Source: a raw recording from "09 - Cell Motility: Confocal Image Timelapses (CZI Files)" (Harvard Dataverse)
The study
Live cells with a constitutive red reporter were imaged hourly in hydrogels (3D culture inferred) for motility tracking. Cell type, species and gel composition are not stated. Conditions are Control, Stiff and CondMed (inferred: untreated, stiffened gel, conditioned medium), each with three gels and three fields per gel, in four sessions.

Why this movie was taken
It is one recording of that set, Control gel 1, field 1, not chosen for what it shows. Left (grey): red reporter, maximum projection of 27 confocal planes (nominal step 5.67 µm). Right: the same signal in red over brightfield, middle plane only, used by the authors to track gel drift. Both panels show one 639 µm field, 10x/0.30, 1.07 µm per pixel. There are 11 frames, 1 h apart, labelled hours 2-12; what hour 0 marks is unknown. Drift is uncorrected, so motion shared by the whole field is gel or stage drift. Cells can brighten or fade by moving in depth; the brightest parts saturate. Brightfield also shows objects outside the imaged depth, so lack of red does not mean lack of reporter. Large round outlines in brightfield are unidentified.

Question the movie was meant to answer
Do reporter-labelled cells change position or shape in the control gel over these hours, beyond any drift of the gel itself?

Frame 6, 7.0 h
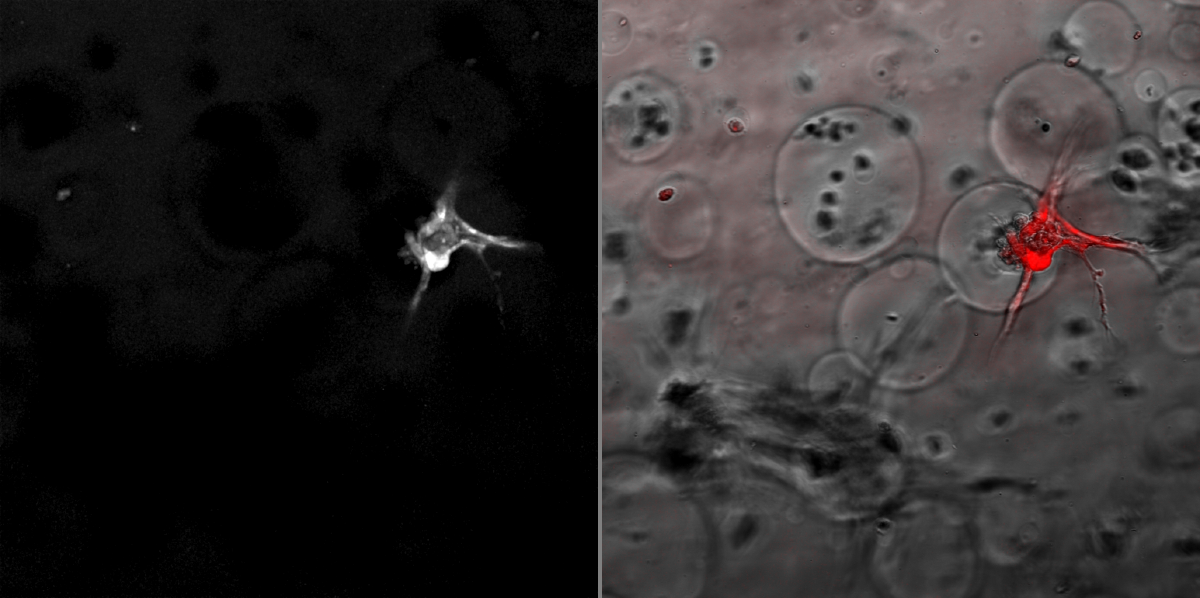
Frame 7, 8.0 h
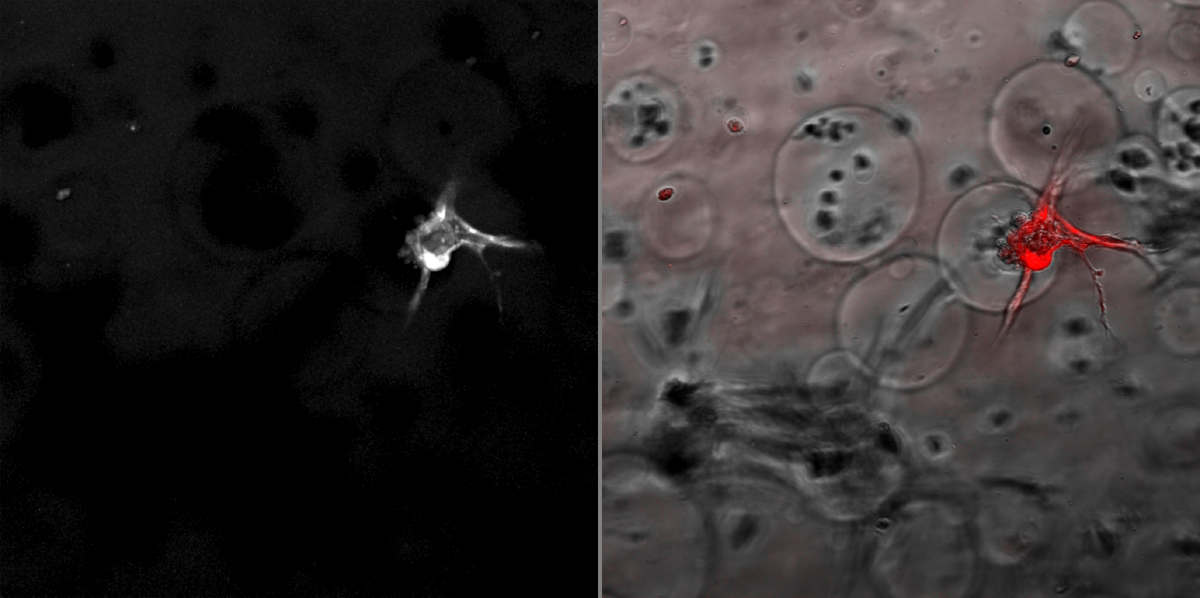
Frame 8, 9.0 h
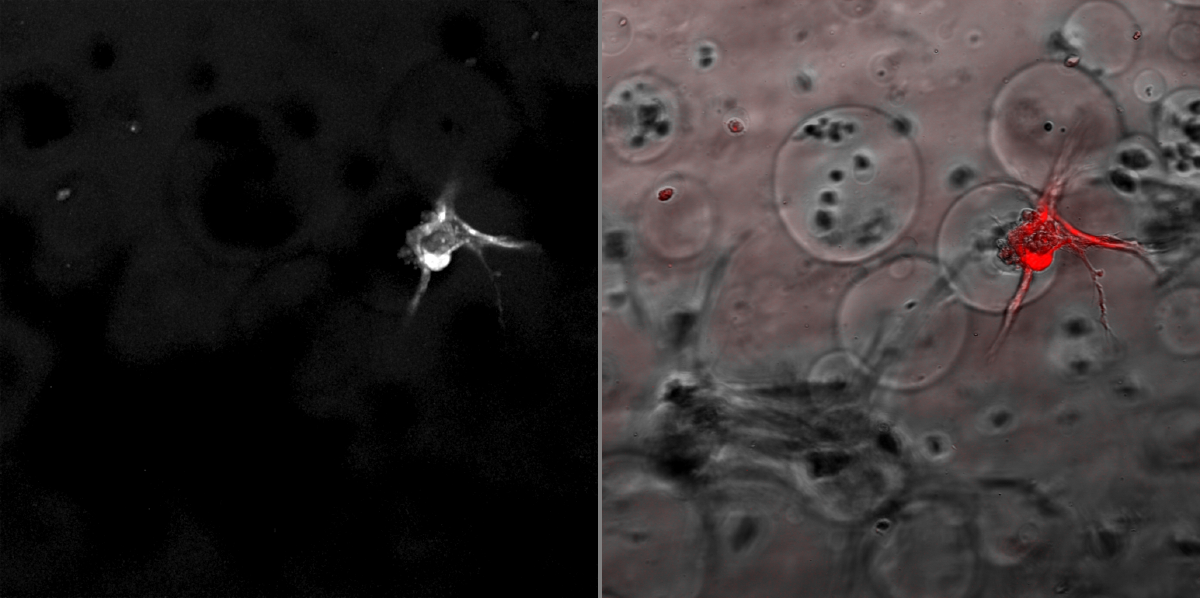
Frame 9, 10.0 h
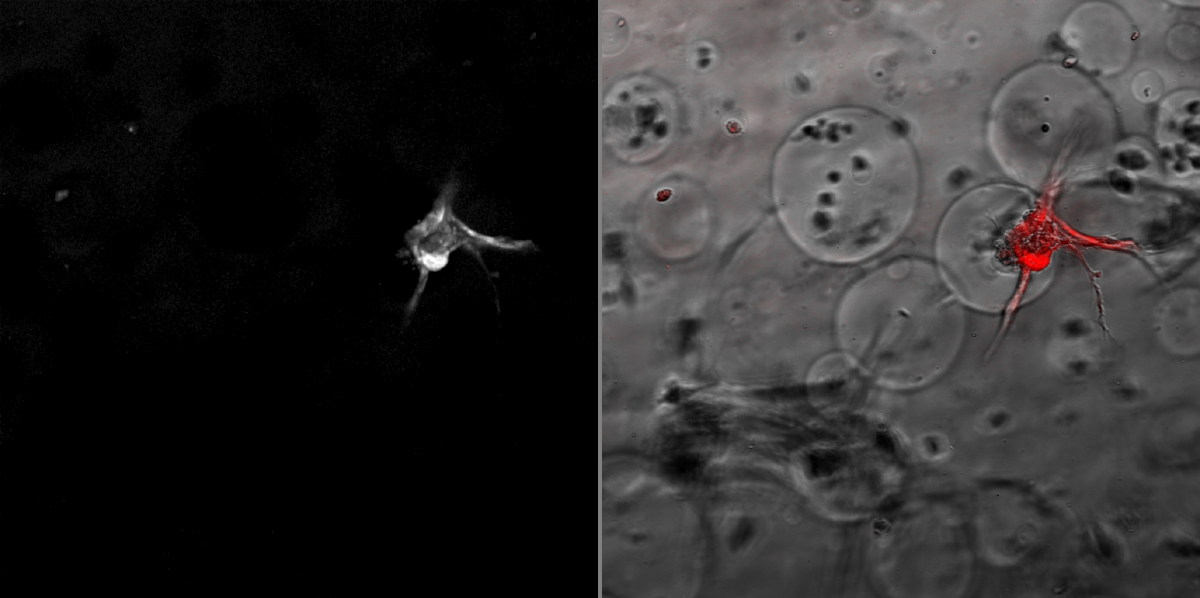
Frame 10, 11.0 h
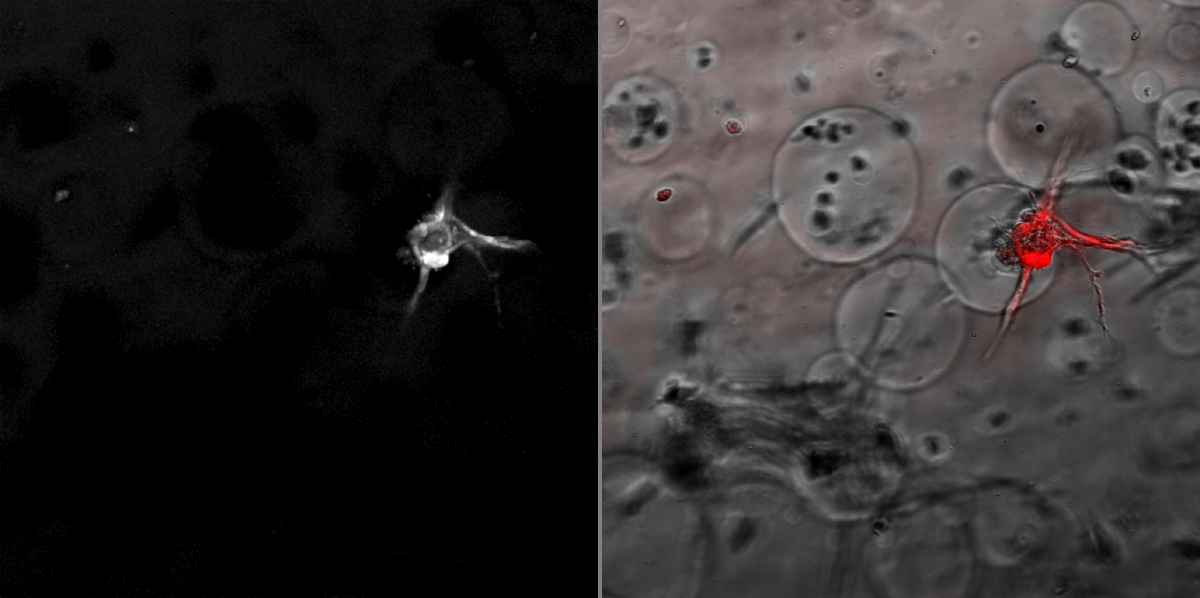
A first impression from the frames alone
A second unlabelled elongated object may leave the same site at the same time, diverging from the first. Seen: the notes follow one spindle, but the close-ups suggest a pair. At 7 h two faint strands form a V around the fixed dark patch above the end mass. At 8 h both are clear and at 9 h both are thinner and longer. One becomes the known spindle heading for the large round outline. The other extends the opposite way, toward dark material near the field edge. At 10-12 h a dark body lies there and changes shape, while the V's base has cleared. Inference: two cells may be leaving one cluster almost together, through a shared cue, a local matrix opening or recent division. Two arms of one branched cell that later separated, or fibres moving through focus, are alternatives. If real, it makes a single tilting fibre a less likely account of the known spindle.

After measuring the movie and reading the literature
Two unlabelled objects diverge beside one dark clump
In one recording of a cell-filled gel, two slender objects without detectable label, most likely cells, appear beside the same dark clump within one or two hours of each other and move apart, each travelling just over a tenth of a millimetre.

What could not be tested comes first. Whether one cell, two cells or two sisters are present needs the other brightfield planes at 5-8 h, a nuclear count or faster sampling, none of which the decoded movie holds. The evidence is one pair in one movie; none of five other movies shows a pair.

The suspected partner of the known spindle is there. The left body darkens slightly at 6 h and is clear at 7 h; the right is weak at 7 h and clear at 8 h, so they appear within one or two frames of each other. By 12 h the left has travelled 108 um and the right 125 um, while their separation grows from 73 to 169 um. At 8 h they are alike in size (433 and 388 px). Their long axes meet at the dark tip of the end mass, but the exit itself is hidden. The left track is specific: none of 600 random copies here, or 1500 in other movies, matched it under the strict rule; for the right, 3 of 600 and 6 of 1500 did.

Could the imaging produce this? Fluorescence is a projection, but the tracks are seen in a single brightfield plane, so projection or averaging cannot create them. A single plane can make a depth-changing object appear to lengthen, fade or detach. Drift is excluded. Global refocus is unlikely because fixed outlines stay sharp from 5 to 12 h, and the fluorescent haze darkens as the objects pass, clearly for the right and at 9-11 h for the left. The dark body at the edge is not old material: the earlier blob remains separate.

Two parts of the reader's description need correcting. The paths form a V of 54-65 degrees, not opposite directions, and the 'fixed' patch shifts about 19 um.

Best reading, about 70%: two cells emigrate from one corner of a multicellular mass. Guidance by matrix and a shared trigger are untested. Against it, strands in two other movies lengthen with their base in place, so a branched cell remains about 10%. Division remains about 12%: a nearby body shortens at 4-5 h, but it is small and its remnant stays behind. Lack of red is uninformative; a labelled cell in another movie loses its red while still visible in brightfield.

The record does not mention this and no paper was found. The nearest opened paper, PMC8887745, already shows single cells detaching from aggregates and invasion along radial fibres. What is left as new is one near-synchronous pair, of modest interest.

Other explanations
1) Sister cells from a division at the mass, about 12%. For: near-synchronous, similar size, mirror-like V; a body right of the patch shortens between 4 and 5 h. Against: no mother of adequate size (that body is about 95 px at 2-3 h, its remnant 38 px at 6 h; thresholds differ from those for the pair) and the remnant stays behind. Mothers in 3D need not round (PMC4872764), so not excluded.
2) Two arms of one branched cell that later separate, about 10%. For: V at 7-8 h with near bases; dark signal still trails from the left body at 8 h, and strands in 2 other movies lengthen with the base in place. Against: both become separate travelling bodies and the left has no visible link from 9 h.
3) Fibres tilting or moving through focus, about 5%. Against: fixed outlines stay sharp, trailing ends clear as leading ends advance, haze shadow moves. Blur of each body does change, so depth changes are likely part of the picture.
4) Edge material refocused (the reader's refuter), about 2%. Against: ordered track from 7 h; old edge blob stays separate.
5) Gel or stage drift, under 1%.

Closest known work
NEAREST: PMC8887745 (opened, passages): cancer spheroids in collagen invade preferentially along radial fibres and single cells detach into the gel after two days. Same: single cells moving outward from an aggregate. Differs: known cells, visualised fibres, no synchronous pair in the passages read. What is left as new: only that two objects did so within 1-2 h from one corner, seen once.
PMC6342997 (opened, passages): fibroblasts leave chimeric spheroids radially and cancer cells travel along their protrusions. Differs: labelled, two cell types.
PMC4872764 (opened, passages): over 75% of HT1080 cells in 3D collagen divide while elongated, along the long axis. Bears on the sister rival; has a visible mother and histone label.
PMC4739727 (search abstract only): fibroblast clusters remodelling fibrin over 24 h.
PMC5702049 (search abstract only): sister separation in intestinal organoids; different system.

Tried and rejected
Red signal at either object: none. Rounded mitotic mother at 4-7 h: only a body that shortens and a small nub. Dark-tip area as a count of departures: declines from 2 h, before the event, and fragments at 10 and 12 h, so it does not support a stepwise loss. Right-path ordering test starting inside the patch failed (rho 0.41) because the patch moves onto the path; started beyond it, the order is perfect over 8-12 h, but 3 of 600 random copies also pass. Three further possible departures from the same mass (right strand, lower left, below): weak and mostly unordered, not claimed. Haze shadow for the left object before 9 h: uninformative, that corner is already dark. My earlier count of 2 of 5 movies with moving unlabelled bodies was narrowed: those strands lengthen but are not seen to leave.

